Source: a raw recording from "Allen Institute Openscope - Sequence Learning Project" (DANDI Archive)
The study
Head-fixed mice on a running wheel passively watch three 2 s natural movie clips (A, B, C) while two-photon imaging covers four visual cortical areas at two depths each. Random-order sessions come before and after training on the fixed sequence A-B-C. The study asks whether cortical neurons come to predict a learned sequence, and whether this is common to several areas.

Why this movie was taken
It is one excerpt of many, not chosen for its content. It shows repeats 22-32 of 500, 2 min into a training session, with 2 earlier training sessions on record. Awake male, 139 days old, Cux2-CreERT2;Camk2a-tTA;Ai93(TITL-GCaMP6f); PM, 270 µm deep. GCaMP6f in upper-layer excitatory neurons brightens when a cell fires. Left: fluorescence. Right: dF/F against each pixel's median in this clip, 0% (black) to +71% (white), with extra smoothing; flickering speckle is noise. 142 frames, about 0.42 s apart, 0-59.25 s; each averages 4 raw frames, so fast events blur. Pixel 1.18 µm; single plane, motion-corrected, cropped. Clips run back to back: C from 0.8 s, A from 2.8 s, B from 4.8 s, each recurring every 6 s. The mouse runs throughout (3 s means 8-23 cm/s).

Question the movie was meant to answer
Which cells, if any, change in brightness, when, and is there any relation to the clips or running?

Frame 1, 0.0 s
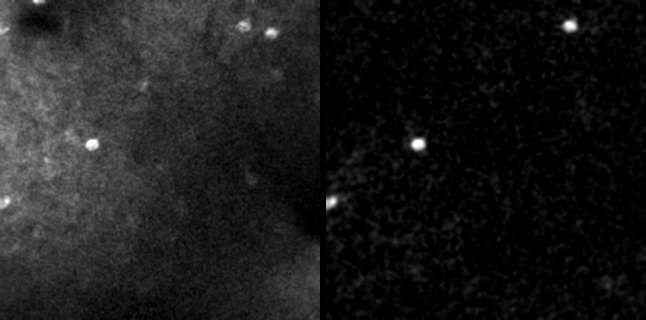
This plane of PM, a higher visual area, holds upper-layer excitatory neurons embedded in neuropil, the mesh of their dendrites and axons. PM neurons receive visual drive largely from primary visual cortex, along with thalamic and feedback input, and in other work running and arousal modulate such responses. Spikes open voltage-gated calcium channels, and GCaMP6f binds the incoming calcium and brightens, then fades over several hundred milliseconds, so a bright soma reports recent firing. The experiment asks whether repeating A-B-C teaches these cells to anticipate the next clip. This excerpt, early in the third training session, can show clip-locked firing but cannot alone separate prediction from a plain visual response.

Activity is sparse now, late in clip B, with the mouse running. Three somata stand well above their own medians in dF/F: an isolated cell near the brighter neuropil, one cut by the field edge, and the dimmer of a close pair. The pair's brighter member shows no dF/F rise, so it is near its usual level; its brightness could reflect high resting calcium or strong expression. The neuropil is near baseline, and the dark patch in it is probably a blood vessel. One frame cannot reveal when the three began firing, or whether B drove them.

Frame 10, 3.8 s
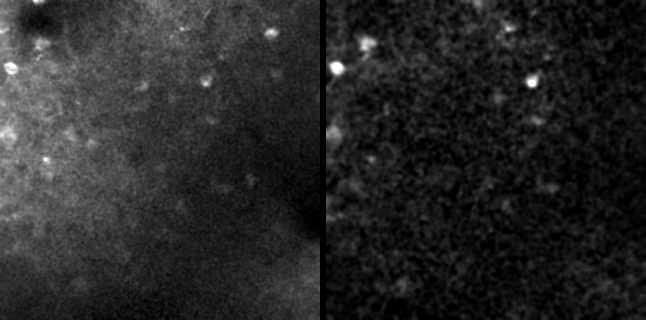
PM's active set turns over within seconds: few cells fire at once, and different ones fire as the clips change. The edge cell stops firing and drops close to baseline by 0.4 s, and the isolated cell follows by 1.3 s, as expected once GCaMP6f releases its calcium. The pair's dimmer member stays bright until 1.3 s, so it probably kept firing across the B-to-C change. A cell lower in the plane is already bright at 0.8 s, too close to C's onset to assign to C, and stays so through 1.7 s before fading.

By 2.5 s only one soma is moderately bright and the rest of the plane is nearly quiet. After A begins at 2.8 s, a few somata rise by 3.4 s; by 3.8 s two fire strongly and one beneath the vessel somewhat less. The neuropil rises broadly too, by about 7%, probably from shared input to many axons and dendrites, though arousal or slight axial movement could contribute. Timing fits a response to A, but one pass cannot establish clip locking. The pair's brighter member stays steady, supporting a high resting signal.

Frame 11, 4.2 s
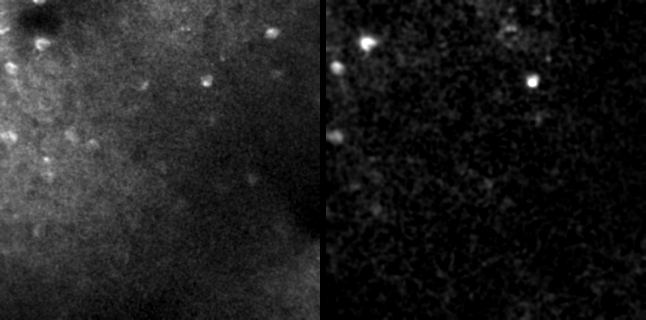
Within clip A, 1.4 s after its onset, PM's active cells are following different time courses, so they do not simply rise and fall together with the clip. The soma beneath the vessel goes from moderate to strong dF/F, so it probably kept firing or fired more. The strongly active cell near the field edge dims clearly, as expected if its firing slowed or stopped and GCaMP6f is releasing calcium. The other strong cell stays bright, and a weaker soma at the edge holds a moderate signal. These differences could reflect tuning to different moments in A's changing scenes, though one pass cannot separate that from spontaneous firing.

The broad neuropil rise has already largely subsided, as have several faint somata. A brief volley of shared input could explain this, but such a quick, widespread drop also keeps slight axial movement possible. Running continues throughout, so it alone does not explain why these cells diverge.

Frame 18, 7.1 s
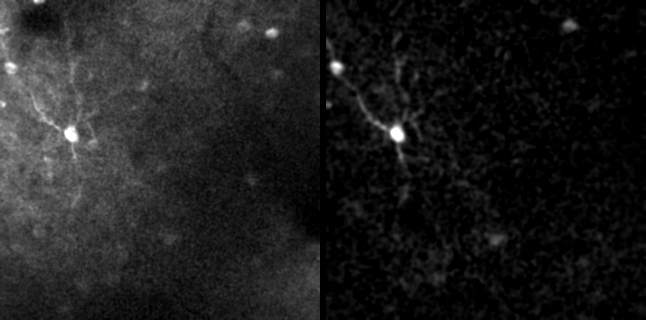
One PM neuron has just fired hard enough to fill its soma and dendrites with calcium. It shows only a faint rise at 6.7 s, then at 7.1 s, just after C's onset, its soma and several branching processes are all bright. Probably a burst of spikes propagated back into the dendrites and opened their calcium channels, perhaps joined by local dendritic spikes. Timing fits an early C response, but nothing comparable appeared near the previous C onset, and one event could be spontaneous. A process runs toward the active edge cell, but that cell was already bright, so this gives no evidence of a connection.

Before that, A's active cells faded, leaving the plane nearly quiet by 5.0 s. The edge cell active in A is bright again by 5.9 s and stays so through B, so it is not exclusive to A; the other strong A cell reactivates briefly at 6.3 s. The pair's dimmer member brightens at 6.7 s, near the B-to-C change as before: a first hint of clip locking, from only two passes.

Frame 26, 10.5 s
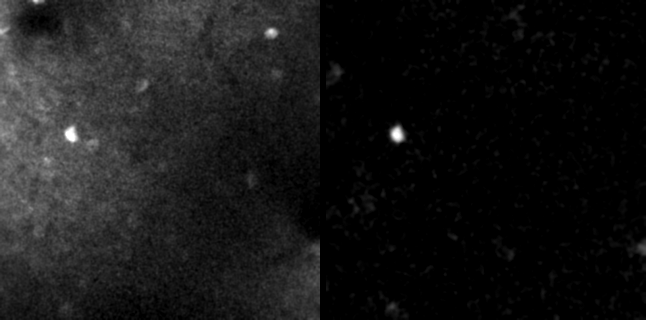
The highly active neuron appears to fire at least twice, with its dendrites losing calcium signal faster than its soma. Its dendrites are brightest at 7.6 s, vanish by 8.4 s while the soma stays bright, then light up again at 8.8 s and fade by 9.7 s. Thin processes have a high surface-to-volume ratio, so pumps and diffusion probably empty them sooner. Surrounding cell outlines and the steadily bright neighbour hold through 8.4 s, so a focus shift is unlikely to explain the gap. The soma exceeds the dF/F scale, above 71%, until 10.1 s, which hides how its own calcium moved between the two events.

The second event falls at the C-to-A change, too close to onset to credit A. The neuropil rises broadly with it, by about 5%, the nearest match so far to the rise seen in mid A at 3.8 s, so such rises are not tied to one clip phase.

At 7.6 s the dendrite continues past the edge cell while that cell is dim, so the two can be active separately, though both brighten at 8.8 s.

The pair's dimmer member again fades during C, strengthening the hint of locking to the B-to-C change. By contrast, the cell group and neuropil rise seen at 3.8-4.2 s do not recur at 10.1-10.5 s, so that A response was not reliable.

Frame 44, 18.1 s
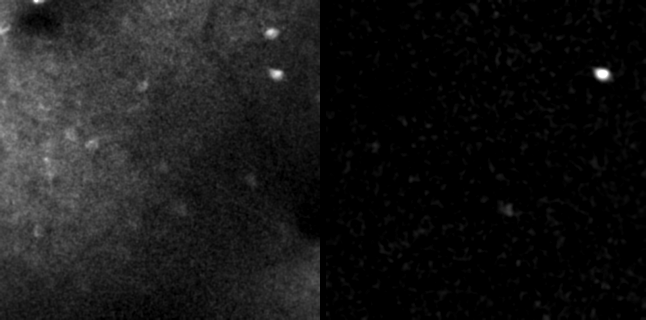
PM's activity passes from one neuron to another: the soma still loaded with calcium at 10.5 s fades to a weak signal by 11.8 s, and a neuron just below the close pair takes over. This is a third cell, separate from both pair members. It rises at 15.5 s, during A, and by 16.8 s its soma and branching dendrites are filled with calcium. The rise precedes B, so B cannot have started it; a burst invading the dendrites is likely, with an A response or spontaneous firing both possible.

By 17.6 s the dendrites have cleared while the soma stays bright through 18.1 s, as in the earlier neuron. The steadily bright pair member does not change, making faster dendritic calcium clearance more likely than a focus shift.

The pair's dimmer member fires in C again, but later: quiet at 13.0 s, it rises at 13.4 s, peaks at 13.9 s, 1.1 s into C, and fades by 15.1 s. Its activity has now included part of C on three consecutive passes, so a broad C preference fits better than locking to the B-to-C change. The neuron that was active through C on the previous pass stays silent, which weakens its C response. Running continues throughout, so it alone does not explain this turnover.

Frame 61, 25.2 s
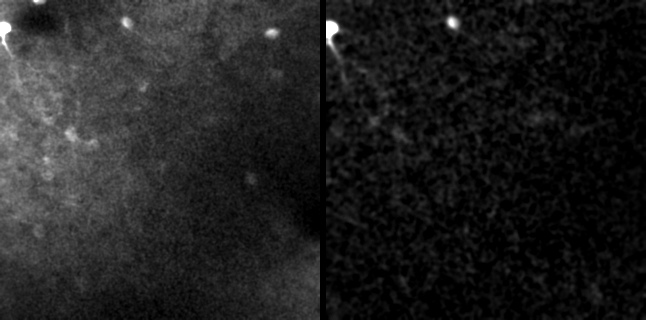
PM fires in short bouts with near silence between them. The neuron that was loaded with calcium falls to a faint signal by 19.3 s, while a cell lower in the plane fires strongly at 18.5 s, late in B, reaching about 58% dF/F before fading through early C. It was also active late in the first B, around 0.4 s, a weak hint of a late-B response that other passes did not repeat. The plane is nearly quiet by 20.6 s, late in C. About 1.1 s into A, one neuron is bright in its soma and nearby dendrites, and a second soma rises moderately. By 22.7 s the first has dimmed and lost its dendritic signal, the second has gone dark, and somata beside the vessel and lower in the plane have risen, so the active set changes within A. All are near baseline by 24.0 s, during B.

Two more neurons rise at 24.8 s, in the frame that meets C's onset. By 25.2 s one of them, an edge neuron beside the vessel, is intensely bright with its dendrite, probably after a burst, and the other fires strongly. Their start is too close to C's onset to credit C. A weak, broad neuropil rise could reflect shared input, arousal or a focus change. No matching strong response appeared at 13.0 or 19.3 s, and the edge neuron had also been bright late in A at 4.6 s, so reliable C locking remains unsupported.

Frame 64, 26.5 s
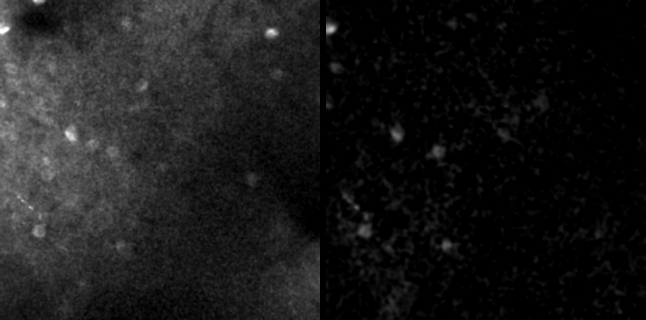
PM's firing passes through several neurons during clip C, each with its own time course. The intensely active neuron beside the vessel loses its dendritic signal by 26.1 s while its soma stays bright, then the soma dims clearly at 26.5 s, so it too shows dendrites losing calcium signal before the soma. The other strongly active soma halves by 25.6 s, so its firing was probably brief.

The highly active neuron of 7.1-10.5 s fires again: its soma, in the same place in the brighter neuropil, is faintly raised at 25.2 s, peaks at 26.1 s near 46% dF/F and is fading 0.4 s later. This is its second C pass out of the five seen, weaker than the first, so it favours C but does not respond every time. A nearby soma joins at 26.1 s, and two lower in the plane rise by 26.5 s. A thin beaded process brightens at 26.1 s, before the lower soma near its end; it could be an axon with boutons or a dendrite, and no link is shown.

Such staggering fits tuning to different moments of C, but spontaneous firing remains possible. The steadily bright soma is unchanged, so a focus shift is unlikely to explain it all.

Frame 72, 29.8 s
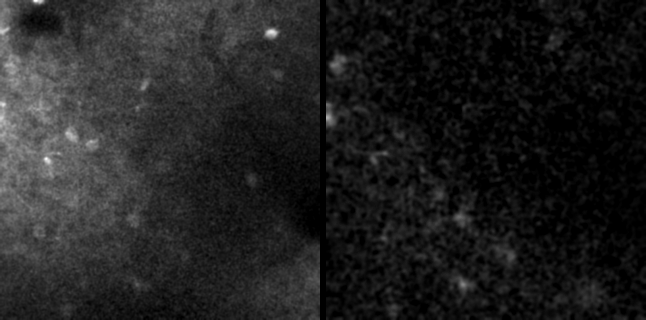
PM partly replays the cell group of the first A pass as A replaces C. One of the two lower somata that were rising late in C peaks at 26.9 s, only 0.1 s into A, so its firing began before A; by 27.7 s it has mostly faded. An edge soma that was moderately active in the first A rises at 27.3 s, 0.5 s into A. By 27.7 s the edge cell that was brightest at 3.8 s is intensely bright, probably after a burst, and the other strong cell of 3.8-4.2 s is active too, along with a compact spot above another soma. The soma beneath the vessel, also active then, rises only weakly at 28.2 s. Several cells returning at the same phase supports a real A response, though the passes between did not show the group together.

The edge cell dims by 28.2 s, when two somata near the upper edge appear; one strengthens by 28.6 s. The beaded process is active again at 28.6 s while the lower soma near its end is quiet, weakening any link between them.

In B, the edge cell rises again and a few lower somata join, so it is not exclusive to A. A weak neuropil rise at 29.8 s, about 4%, could be shared input; the tissue does not visibly shift sideways, but a slight focus change remains possible.

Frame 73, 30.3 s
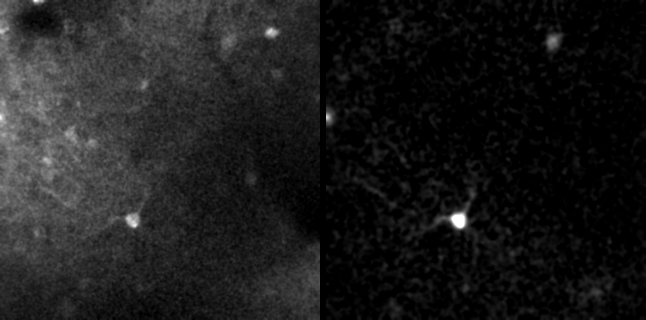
One of the lower somata that had begun to rise in B now fires hard: it goes from a weak signal at 29.8 s to an intense one, with calcium filling at least two dendrites. It probably fired a burst of spikes that spread back into the dendrites. Soma and dendrites are bright in the same frame, so the images cannot show which led. At 1.5 s into B, the burst precedes C's onset, so C cannot have caused it; a response to late B, anticipation of C and spontaneous firing all remain possible on one pass.

The other lower somata fade to near baseline, so this group does not fire as a unit. A soma near the upper edge rises moderately, and an edge soma stays active. A faint thin process has no visible connection to the bursting cell.

The weak neuropil rise has largely gone while the bursting cell brightens, so the two do not share a time course. The tissue holds its position between the two moments, which leaves shared input the simpler reading of the neuropil rise, and a focus change could not explain so strong and localized a signal.

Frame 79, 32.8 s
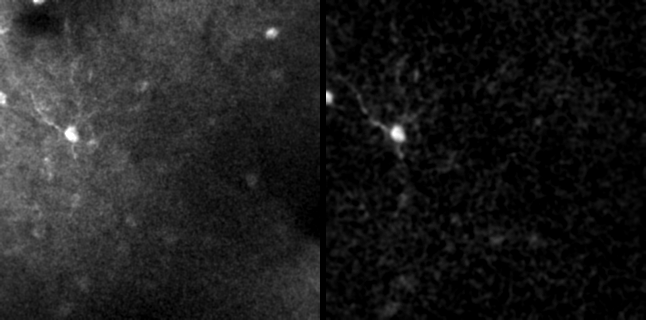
PM's activity passes to two more neurons as C runs its course, with a near-silent gap between them. The late-B burst cell has lost its dendritic signal by 30.7 s, while its soma fades gradually until 32.4 s, again the dendrites-first loss of calcium signal.

A soma beside the vessel, quiet at 30.7 s, is intensely bright with a dendrite at 31.1 s, about 0.3 s into C, then dims to a weak signal by 32.4 s. It lies across the vessel from the edge neuron active at 25.2 s, so these are two different cells and their early-C firing is no repeat. The same soma was instead moderately active at 22.7 s, late in A, which argues against a pure C preference.

At 32.8 s the neuron of 7.1-10.5 s and 25.2-26.9 s again fills its soma and dendrites, probably after a burst, and as at 8.8 s this falls at the C-to-A change. It was dark at 32.4 s and A has only just begun, so late C, anticipation or spontaneous firing are likelier causes than A itself. The edge cell now active lies apart from the one at 30.3 s, so at least two cells fire along that border.

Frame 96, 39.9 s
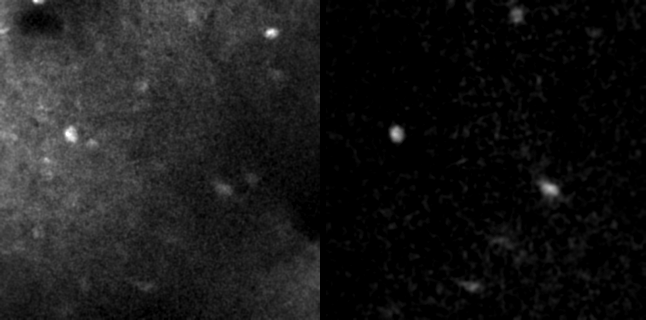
PM's activity returns to the neuron that fired at the last C-to-A change. Its dendrites have cleared calcium by 34.0 s, 1.2 s into A, while its soma stays bright, then fades to baseline by 36.1 s in B, when the plane is almost silent. Its soma is faintly raised at 36.6 s and fires strongly with its dendrites by 37.0 s, 0.2 s into C. It dims at 38.2 s, then soma and dendrites light up again at 38.7-39.1 s, around A's onset, probably a second burst. By 39.9 s the dendrites are dark and the soma is dimming. In the same place and with the same dendrites as at 7.1-10.5 s, it has now fired both early in C and near the C-to-A change on more than one pass. That favours a C-related response, possibly anticipation of A, but skipped passes make it unreliable.

The pair's steadily bright member fires as well: at 38.2 s, 1.4 s into C, it rises by nearly half above its usual level and its own dendrites appear, then fades over about a second. It is therefore a responsive neuron with a high resting signal.

A lower soma rises from faint to bright during C and is quiet by 39.9 s, when a different neuron fires strongly 1.1 s into A. A weak neuropil rise, greatest at 39.1 s, could reflect shared input.

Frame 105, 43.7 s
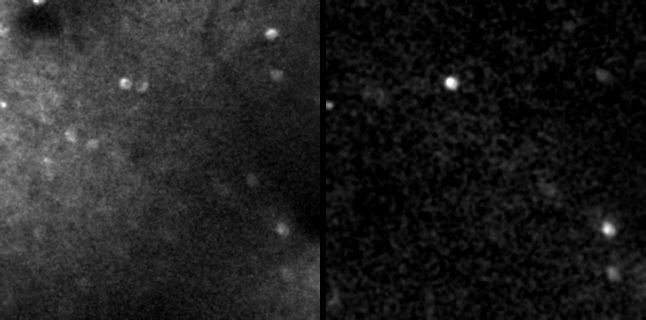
PM's activity moves through three sets of neurons as A gives way to B and then C. The neuron active since the C-to-A change is back near baseline by 41.2 s, as calcium leaves its soma. The strongly firing A cell instead keeps a moderate signal across the A-to-B change, still there at 41.6 s and fading by 42.4 s. That is longer than a single GCaMP6f decay, so it probably kept firing into B.

About 0.4 s into B, the neuron just below the bright pair lights up, and by 41.6 s its long thin dendrite is bright as well. Its soma is still intense at 42.0 s with only the nearest dendrite bright, then fades, again consistent with faster loss of dendritic calcium. This is the neuron that filled its dendrites at 16.8 s. That earlier rise began in A and this one begins in B, so its timing does not yet point to one clip.

Three somata rise together by 42.4 s, late in B, and are quiet by 43.7 s, so C did not start them. A soma faintly raised at 42.9 s is intensely bright by 43.3 s, 0.5 s into C, and one near the field edge joins it by 43.7 s. A dim soma beside the edge cell brightens too. A weak neuropil rise accompanies them, with no visible shift of the tissue.

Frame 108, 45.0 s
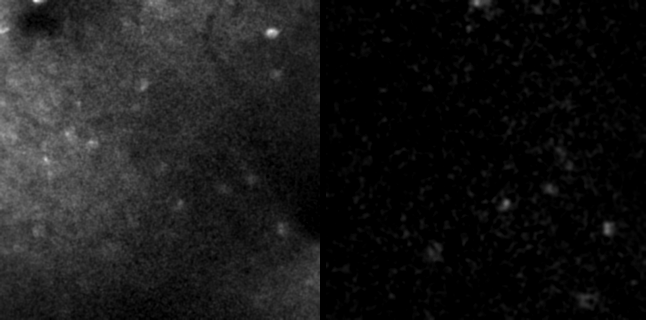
PM's strong early-C activity collapses and gives way to weaker, staggered firing through the rest of C. The intensely active soma in the brighter neuropil falls to a faint signal by 44.1 s and is gone 0.4 s later, so its firing was probably a brief burst. The soma near the field edge dims more gradually and still holds a moderate signal at 45.0 s; it probably fired longer or cleared calcium more slowly.

Two somata between them are raised at 44.1 s, about 1.3 s into C. One brightens further by 44.5 s and then fades. The other has already dropped, so they do not fire as a unit; it is the cell that fired from A into B at 39.9-41.6 s, so it is not tied to A. A few weak somata at 45.0 s come too soon after A's onset to credit A; the one at the upper edge was already faintly raised.

No neuron lights up its dendrites at this C-to-A change, unlike at 8.8 and 32.8 s, so any such locking remains unreliable.

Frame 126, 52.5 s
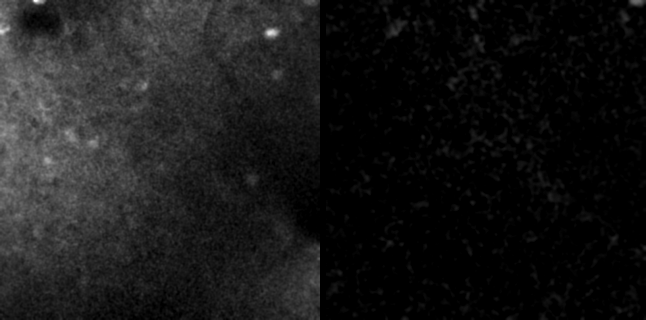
PM goes through one of its quieter stretches, broken by brief, isolated firing. At 45.4 s, 0.6 s into A, a soma at the field edge fires strongly, to about 68% dF/F, and is faint again 0.4 s later, so the firing was probably a short burst. The same soma was moderately active 0.5-0.6 s into A at 3.4 and 27.3 s. That is three passes at one phase, a hint of A locking with most passes skipped. By 46.2 s the plane is quiet. The soma beneath the vessel, strong at this phase on the first pass, is barely raised.

At 47.5 s, 0.7 s into B, one soma in the brighter neuropil reaches about 40% dF/F, with calcium-bound GCaMP6f filling its cytoplasm around a dimmer centre, probably the nucleus. No dendrite lights up with it, and a few cells below it rise weakly. All are dark by 48.7 s.

In C, the pair's steadily bright member rises at 49.2 s, more weakly than in C at 38.2 s, and two neighbouring somata at the field edge rise at 50.0 s and fade by 51.3 s. The neuron linked to the C-to-A change shows no lingering soma signal 0.5 s into A, a second consecutive pass without a strong response, which weakens the case for reliable anticipation. Only a corner edge cell is clearly active by 52.5 s. Running continues, so it alone does not keep these cells firing.

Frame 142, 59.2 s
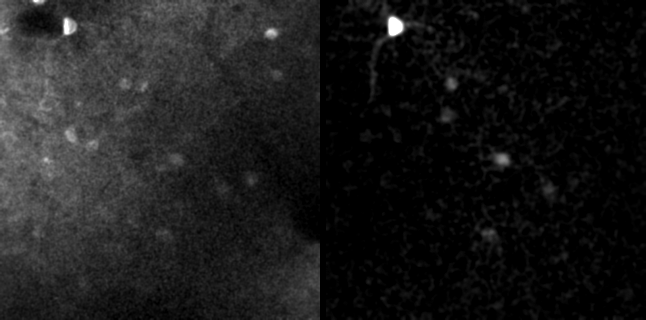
PM ends the clip with strong bursts in two neurons, one after the other. Early in B, the neuron just below the bright pair fires with its dendrite (53.4 s), so it has now fired early in B twice, after a first event that began in A. The cell seen in A at 39.9 s fires with it, and the pair's dimmer member follows at 53.8 s. That group is mostly dark by late B. By 55.9 s, in C, two others have taken over, one of them the isolated cell of 0.0 s.

The neuron linked to the C-to-A change is stirring at 56.7 s, just before A, and by 57.1 s, 0.3 s into A, its soma and branching dendrites are full of calcium, probably after a burst. The dendrites clear by 58.0 s, before the soma. That timing recurs after skipped passes; anticipation, late C and spontaneous firing stay unresolved.

A neuron beside the vessel rises at 58.4 s, late in A, and by 59.2 s, 0.4 s into B, it and its dendrite are intensely bright, so B did not start it. It is the cell seen early in C at 31.1 s and late in A at 22.7 s, so it follows no single clip. No strongly firing cell tracks the clips on every pass, although several recur at similar phases, and continuous running alone cannot explain their timing.

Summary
Excitatory neurons in PM fire sparsely. Spikes admit calcium, GCaMP6f binds it and brightens, and the soma then fades as calcium clears. Three somata were active at 0.0 s, and the active set then turned over within seconds, with near silence around 20.6 and 36.1 s; in this mouse line isolated single spikes usually escape detection in fields this large (PMC8060029), so quiet is not silence. Some neurons probably fired bursts that filled soma and dendrites with calcium (7.1-8.8, 16.8, 25.2, 30.3, 31.1, 32.8, 37.0-39.1, 41.6, 57.1 and 59.2 s). One neuron accounts for many of these, active in five of ten stretches from C into A (7.1-11.3, 25.2-26.9, 32.8-35.3, 37.0-40.3 and 56.7-58.4 s). Its signal faded with a time constant of about 0.5-1.1 s, not clearly slower than other strongly active cells. Neighbours rose and fell at different times, so they did not act as one group. Broad neuropil rises of 3-7% (3.8, 8.8, 25.2, 29.8, 39.1 and 43.7 s) were brief and fell in different clips; shared input could explain them. The tissue did not shift sideways, though slight focus changes remain possible. By 59.2 s a neuron beside the vessel was firing intensely while several others were weakly active.

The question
The movie shows which cells change and roughly when, and it shows a weak relation to the clips. No strongly firing cell followed them on every pass, but moments at the same clip phase in different passes shared about 1.4-1.6 times as many active cells as other moments. This held for both halves of the cells and peaked at the 6 s repeat. The clearest replay is A at 3.8-4.2 and 27.3-28.2 s. One edge soma fired 0.5-0.6 s into A three times (3.4, 27.3, 45.4 s), and a dim soma brightened faintly early in C on most passes. The C-to-A neuron always started between early C and A's onset but skipped half the passes, so taken alone its timing could be chance. The neuron below the bright pair began in A once (15.5 s) and early in B twice (41.2, 52.9 s); the pair's dimmer member fired around late B and C on the first three passes. In a random-order recording from this mouse and area, activity also followed clip identity, so a plain visual response suffices here and nothing shows prediction. Running never stopped, so its onset effect is untested. Neuropil brightness tended to be lower when the mouse ran faster, but slow drift could cause that, and speed alone does not explain the turnover.

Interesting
1. Dendrites lost their signal before their somata in several neurons (7.6-8.4, 16.8-18.1, 32.8-34.0 s). Thin processes may clear calcium faster, or somatic firing may have continued. I am confident of the pattern, less of the cause: the brightest somata exceeded the display range, and dim dendrites may drop below noise first. Faster imaging with simultaneous electrical recording could test this.

2. Some events filled dendrites, whereas strong ones at 43.3 and 45.4 s showed only a soma. This could separate bursts or dendritic spikes from weaker firing, but the dendrites may simply have lain outside the plane. My confidence is low. Fast volumetric imaging, with recorded or optogenetically evoked spike trains, could test it.

3. One soma was bright throughout, yet it could still respond: it rose by nearly half, with its dendrites, at 38.2 s and by about a quarter at 49.2 s, both in C. High expression, high resting calcium or tonic firing could explain its bright baseline. I am sure of the rises, not the cause of the baseline. Targeted recording, calcium-insensitive excitation of GCaMP and imaging across days could distinguish them.

